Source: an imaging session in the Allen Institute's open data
# Inhibitory neurons in visual cortex keep reporting a picture that has stopped changing

Inhibitory neurons are often described as the cortex's averagers, summing their neighbours' activity and returning a broadly tuned brake. A motionless grating, several seconds old, might be expected to leave little specific trace in them. In this mouse it left a great deal. Four to five seconds after a grating appeared, the inhibitory cells of primary visual cortex still identified which of four it was on 117 of 120 trials. They even separated gratings of the same orientation, one being the other turned through 180°.

That steady report ran beneath much larger swings tied to the animal's own movements. The recording comes from the opening stage of training, and it held a second surprise: the cells most engaged by walking became quieter when the grating changed and water arrived.

## The circuit and the experiment

Cortical inhibition comes from several families of cells. Parvalbumin (PV) cells inhibit excitatory neurons near the cell body, and somatostatin (SST) cells inhibit their dendrites. VIP cells inhibit SST cells and are inhibited by them in return. Lamp5 and Sncg cells make up most of the rest. Here the calcium indicator jGCaMP8s was targeted to all inhibitory cells, so the families were seen together but could not be told apart. Every cell-type assignment below is a guess.

The recording covers 505 cell bodies in one four-month-old male. They lay in eight planes, each 400 µm square, from 40 to 320 µm deep: roughly layer 1 to the bottom of layer 2/3. Each plane was imaged about 9.5 times a second. Activity is given as ΔF/F, the fractional rise in fluorescence, so 0.5 means 50% above baseline.

The head-fixed mouse stood on a wheel and watched a grating for 15 minutes. Every 6 to 12 seconds the grating turned by 90°, with no gap, to one of four angles: 0°, 90°, 180° or 270°. About 0.11 s after each of the 120 changes, 5 µl of water arrived whatever the mouse did. The published protocol uses a static, full-field, square-wave grating at this stage (Garrett et al., 2020, eLife). About 20 s without a grating, presumably a blank grey screen, came before and after.

The mouse licked after every drop, with a median delay of 0.7 s, and did not get faster. Between drops it often checked the empty spout. It walked for 13% of the time, at about 5 cm/s.

## 1. A lasting signal separates gratings of the same orientation

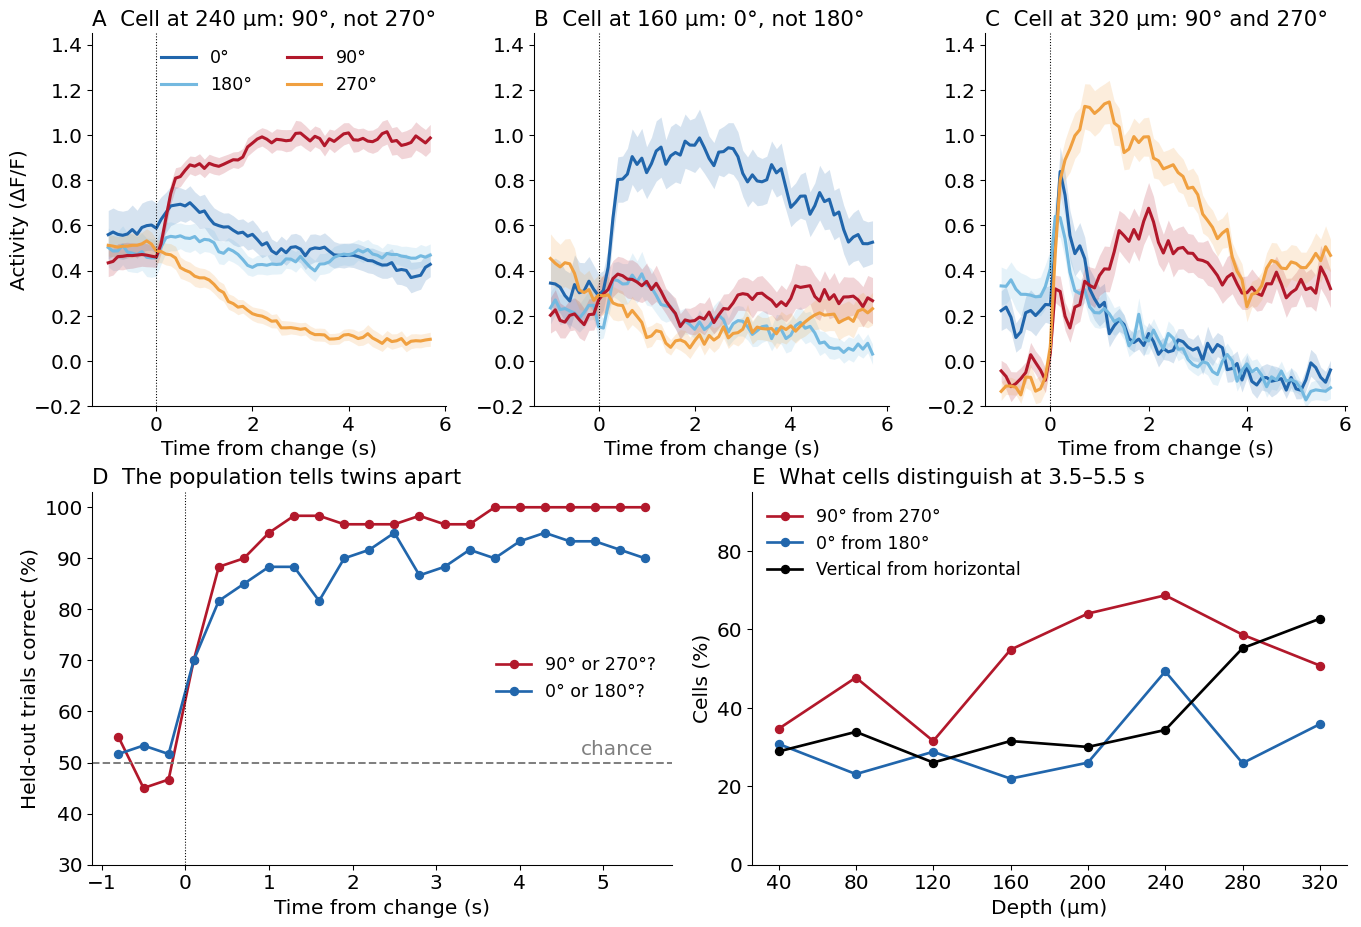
*A–C: three strongly selective cells, with mean and standard error. D: how well the population identifies the grating. E: the share of selective cells at each depth.*

Call 0° and 180° twins, and likewise 90° and 270°. A cell that cared only about orientation would treat twins alike. Yet 3.5 to 5.5 s after a change, with movement and licking accounted for, 51% of cells distinguished 90° from 270° and 30% distinguished 0° from 180°. By comparison, 38% distinguished vertical from horizontal, and only half of those preferred both gratings of one orientation to both of the other. Among the selective cells, the median difference was 0.19 and 0.15 ΔF/F for the two pairs of twins and 0.11 for orientation.

On held-out trials the population told 90° from 270° in 60 of 60 cases, and 0° from 180° in 57 of 60. When a grating stayed up long enough to test at 7 to 8 s, the population still picked the right one of four in 37 of 39 cases. The code was stable, too: the pattern from either half of the session identified 97–98% of gratings in the other half.

In fluorescence, the difference between 90° and 270° tripled between the first and fifth second. Much of that growth is probably calcium accumulating, because the difference in estimated firing was about as large at five seconds as just after the change. The safe conclusion is that the signal persists.

Behaviour does not explain it. Wheel movement and licking identified the grating at chance, and the neural signal was present both in stillness and in walking. A single global cause, such as stray screen light or pupil size, also fits poorly. Cells with opposite preferences were intermingled, and a cell's preference within one pair of twins said nothing about its preference within the other (correlation 0.04).

The likely explanation is stripe position. Turning a grating through 180° can put dark bars where bright ones were, although the session's records do not confirm that it did. A cell fed by sustained light-preferring or dark-preferring inputs from one patch of the visual field would then distinguish twins for as long as they stayed up. Mouse visual cortex has local domains biased towards light or dark (Tring et al., 2022, Nature Communications), so even a cell that averages its neighbours could inherit such a preference. PV cells also receive their strongest input from, and most strongly inhibit, excitatory cells with similar responses (Znamenskiy et al., 2024, Neuron).

## 2. The two kinds of selectivity peak at different depths

The preference between 90° and 270° was lopsided: 200 cells favoured 90° and 58 favoured 270°. This bias peaked at 200–240 µm, where the average cell was 0.15 ΔF/F more active for 90°. It was only 0.05 in the top three planes and 0.04 in the bottom two. At 240 µm, 69% of cells separated these twins. The surrounding mesh of inhibitory processes had the same bias and peak, and discounting everything shared with it narrowed the split to 139 against 99. The other pair of twins leaned two to one towards 180°.

Orientation preference was balanced, with 87 cells favouring one orientation and 104 the other, and it became common only deeper down. It was present in 31% of cells from 40 to 240 µm and in 59% at 280–320 µm.

A shared bias is what one would expect if this small patch of cortex happened to face a bright bar in one twin and a dark bar in the other. Its direction is therefore probably an accident of where the microscope was aimed. The deeper orientation signal may reflect a different mix of cell types, or closer contact with layer 4. With one plane per depth in one animal, both gradients need repeating.

## 3. Each change sets off a brief burst, strongest in deep cells

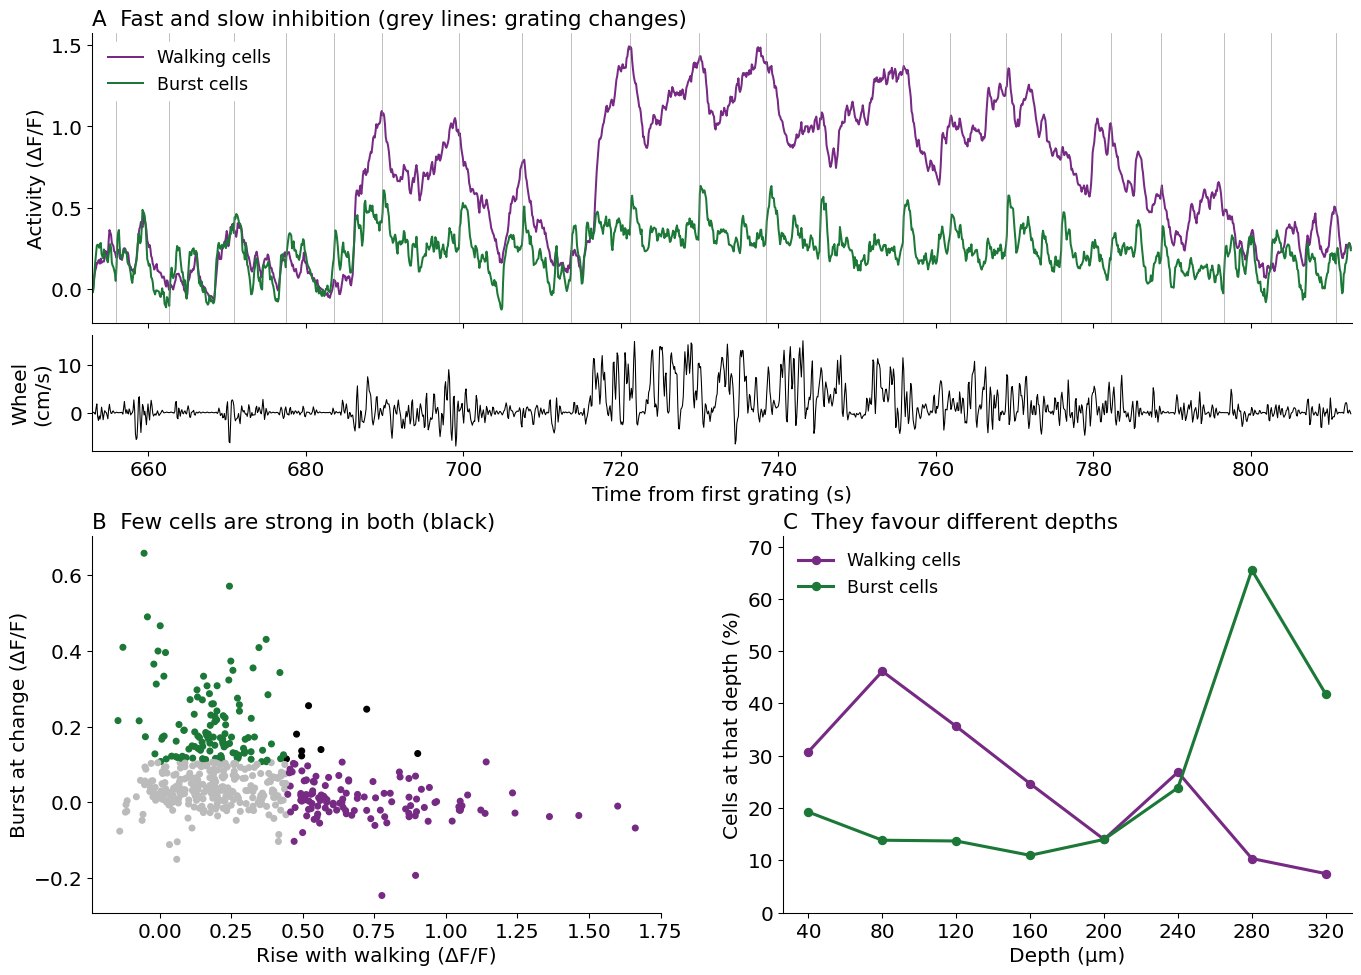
*Burst cells are the quarter of cells with the largest response to a change. Walking cells are the quarter with the largest rise during walking.*

A change excited 299 cells (59%) and suppressed 44 (9%) within 0.4 s. Activity began rising within a tenth of a second, before the water valve opened, and peaked at about 0.2 s. The burst also appeared on the 24 trials when the mouse stayed completely still through the change, so its onset is visual.

At 280–320 µm, 79% of cells were excited and the average response was 0.13 ΔF/F. At 80–160 µm, 43% were excited and the average was 0.04. The topmost plane broke the trend, with 60% excited. The deep burst looks like PV and SST cells being recruited by the wave of excitation that a new image sends up from layer 4.

The burst weakened early and then held steady. In the burst cells the response fell from 0.25 ΔF/F over the first 30 changes to 0.18–0.20 thereafter. The drop remained after allowing for movement and licking, so it may be mild habituation.

## 4. Walking drives a slower, shallower set of cells

Walking raised activity in 412 cells (82%) and lowered it in six. The population mean went from 0.18 to 0.50 ΔF/F, a step more than four times the average response to a change. Wheel movement and licking together predicted 74% of the variance of the population mean in held-out stretches, and adding the stimulus raised that only to 77%. Movement, or the arousal that goes with it, thus largely set how much inhibitory activity there was, while the grating shaped which cells carried it.

The cells most driven by walking were rarely the ones most driven by a change. The two top quarters, 126 cells each, shared 8 members where chance predicts 31. Walking cells made up 46% of the cells at 80 µm and 7% at 320 µm. Burst cells made up 14% at 80 µm and 66% at 280 µm. These are the two ends of a continuum, with no clear gap between them.

They also ran at different speeds. Fluctuations in a typical burst cell lasted about 2 s, measured as the decay of its autocorrelation, against about 10 s in a walking cell. Long bouts of walking inflate the second figure: in five minutes almost free of them, the times were 1.3 and 5 s. The remaining difference may lie partly in how the cells clear calcium. Walking lifted the burst cells' baseline but left their response to a change the same, at 0.21 against 0.20 ΔF/F.

Activity was dense throughout. The median cell was clearly above its own baseline 31% of the time. About 15% of cells were active at any moment of stillness, and 56% during walking. Distinct calcium transients came about five times a minute per cell, typically 0.7 ΔF/F high and 1.4 s wide. They probably reflect episodes of raised firing rather than single spikes.

Other work shows that locomotion raises VIP, SST and PV activity during visual stimulation (Pakan et al., 2016, eLife). It also finds VIP, Sncg and Lamp5 cells more active on average in running than in quiet states (Bugeon et al., 2022, Nature). The walking cells plausibly belong to those last three families and follow a slow arousal signal such as acetylcholine.

## 5. A fidget recruits at least as much inhibitory activity as a new grating

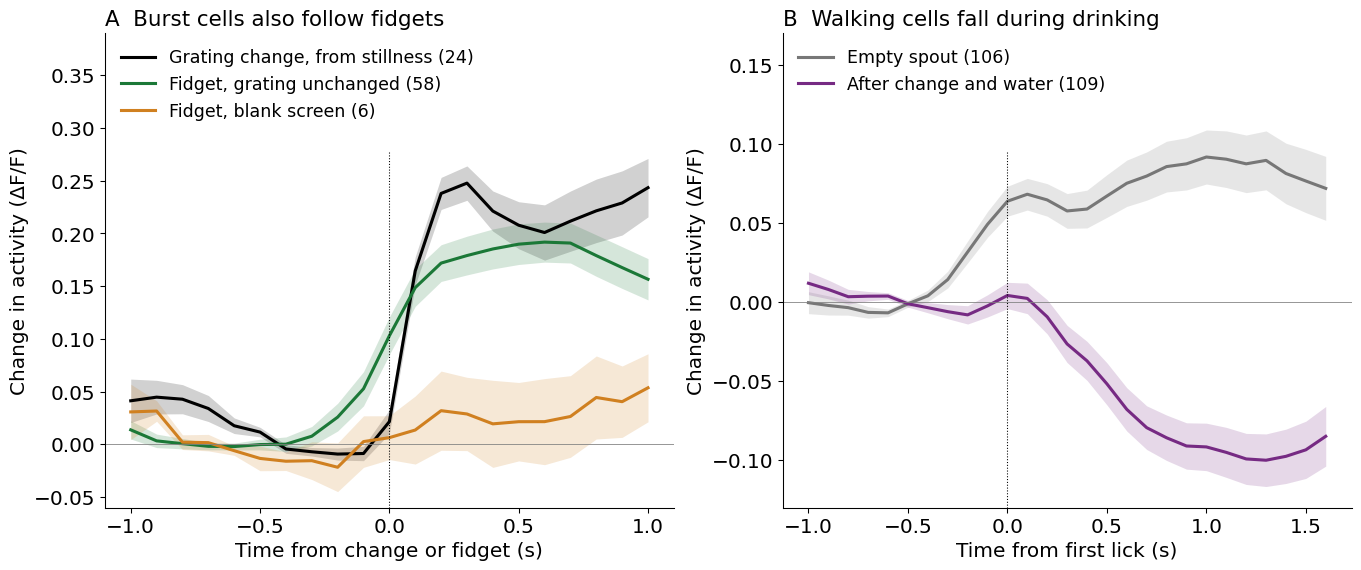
*Means and standard errors, with the number of events in brackets.*

On 58 occasions, well away from any change, the mouse broke a spell of stillness with a small jerk of the wheel. All but one of these fidgets came with a lick at the empty spout. They excited 422 cells (84%). The population rose by 0.12 ΔF/F, against 0.08 for a grating change from the same stillness, each measured from just before its rise. Activity began rising about 0.2 s before the wheel movement was detectable.

The burst cells took part about 70% as strongly as they did for a real change, at 0.17 against 0.24 ΔF/F. Their bursts alone are therefore a poor sign that anything happened on the screen. Across all cells, however, the two patterns were only partly alike. They correlated at 0.42, whereas each agreed with itself across separate trials at about 0.85.

The burst cells' response seemed to need a picture. In six fidgets made in front of the blank screen they rose by only 0.02 ΔF/F. The walking cells rose by 0.09 with the grating and at least as much without it. This selectivity argues against simple movement of the brain under the microscope, although six events are few and they involved less licking.

One guess is that the mouse moves its eyes when it fidgets, sliding the stripes across the retina and refreshing the visual input. In head-fixed mice, rapid eye movements accompany attempted head movements (Meyer et al., 2020, Current Biology). But those eye movements are mainly horizontal and should matter more for vertical stripes, and the average fidget response here did not differ between orientations. The alternative is that a motor or arousal signal amplifies the standing visual drive, and cells did respond slightly more when their preferred grating was up. Without eye tracking, the question stays open.

## 6. The walking cells fall after the grating changes and water arrives

Reward activates most VIP cells across the cortex of mice learning an auditory task (Szadai et al., 2022, eLife). If the walking cells include many VIP cells, they should rise after each drop. Instead, 97 of the 126 fell and two rose. Their mean dropped from 0.43 ΔF/F before the change to a trough of 0.32 at 2.5 s.

Part of this is simply that a walking mouse slowed down to drink, but the cells also fell by 0.08 on the 90 trials without walking. On the 75 trials in which wheel movement increased after the change, there was no net fall. But movement normally raises these cells, and here it did not.

Licking at the empty spout gives the clearer comparison. About a second into an empty bout, the walking cells had risen by 0.09 ΔF/F. At the same point in a rewarded bout they had fallen by 0.09, although the wheel moved equally in both. The gap remained 0.15 after allowing for movement, starting level and number of licks, typically eight with water and two without. The effect was widespread. Relative to their level before the change or the empty bout, 331 of all 505 cells ended lower with water than without, and only 36 higher.

Water always followed a change, so the two causes cannot be separated. On the 35 trials with the slowest licking, the fall began before the tongue reached the spout, which suggests that drinking is not the whole story. The burst cells may inhibit the walking cells, as SST cells inhibit VIP cells, although larger bursts were not followed by deeper falls. Settling down to drink may also be a calmer state than searching for water. If free water excited these cells at all, the effect was outweighed.

## 7. One cell in seven is held down for as long as the grating is on

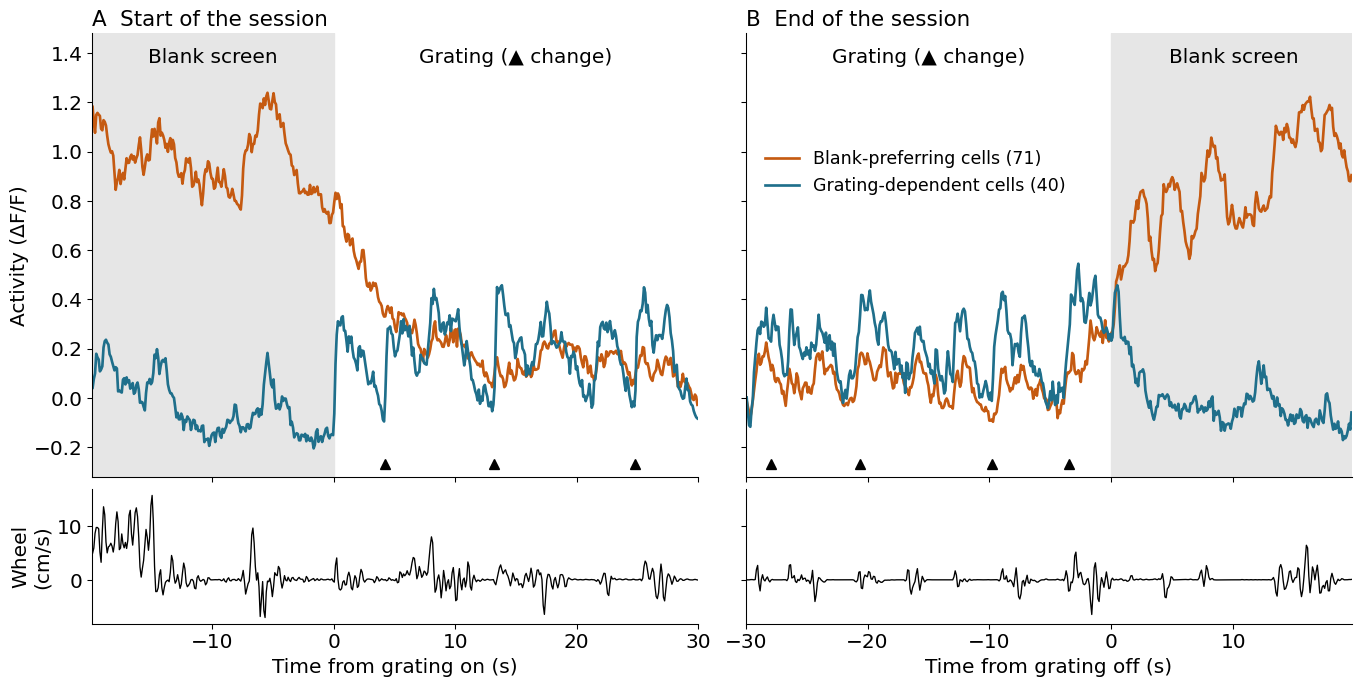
*The two groups were defined by their activity in both blank periods.*

The session's edges revealed a group that the trials alone would have hidden. Seventy-one cells (14%) were more active in both blank periods than in 95% of comparable stretches of grating, once movement was allowed for. Random pairs of grating stretches rarely yielded more than four such cells, and only one pair in a hundred gave more than ten. Without the allowance for movement the count was 45.

These cells averaged about 0.9 ΔF/F on the blank screen and 0.22 during the gratings. Even walking lifted them only to 0.48. Their ΔF/F halved within about four seconds of the first grating. Fifteen minutes later it doubled within about half a second of the last grating's disappearance, and it stayed high for the remaining 20 s. Such prompt, opposite steps rule out a steady drift in the recording. The cells barely responded to changes (0.02 ΔF/F). They occurred at every depth, making up 29% of cells at 40 µm and 4% at 320 µm, though that gradient depends on how each cell's baseline is set.

Forty other cells (8%) did the reverse and were unusually quiet in both blanks. Twenty-five of them were burst cells.

This exchange resembles a known circuit. High-contrast gratings drive SST cells and suppress many VIP cells (Millman et al., 2020, eLife), and gratings also suppress Sncg cells (Bugeon et al., 2022). This session adds that a standing pattern can apparently maintain such suppression for a quarter of an hour, through 120 rewards. A difference in screen brightness, or the absence of water during the blanks, could also contribute.

Activity without a stimulus kept a recognisable, perhaps weaker, organisation. The pattern of which cells fluctuated together on the blank screen correlated at 0.45 with the pattern during gratings. That is at the low end for equally short stretches of grating, which mostly gave 0.4 to 0.8. The burst cells loosened more clearly, their mean pairwise correlation dropping from about 0.30 to 0.16. The single grating offset raised the population by 0.16 ΔF/F, in a pattern unrelated to the usual change response (correlation 0.07). Removing a picture may thus engage the circuit differently from replacing one.

## What the session does and does not show

In this mouse, inhibitory cells in the upper layers carried three signals at once. One was a fast burst, strongest deep, that followed both visual changes and small movements. Another was a slow level, strongest near the surface, that rose with walking and fell after each rewarded change. The third was a persistent pattern that depended on whether a grating was present and on exactly which one.

The lasting stimulus signal is the firmest result. The stimulus log gives about half the gratings almost no duration, but the blank-preferring cells stayed just as suppressed on those trials, so the picture evidently stayed on. The walking results rest on about a dozen episodes, and the blank-screen results on 40 seconds. Cells stacked in neighbouring planes were hardly more correlated than distant ones, so double counting is not a concern.

The surrounding mesh of inhibitory processes shared the movement signals and by itself identified 88% of gratings, so some contamination of single cells is possible. But it predicted their individual preferences only weakly (correlations of 0.3 to 0.4), and the cells identified the grating just as well with its share removed. Excitatory cells were not recorded, so what this inhibition does to its targets remains an inference.

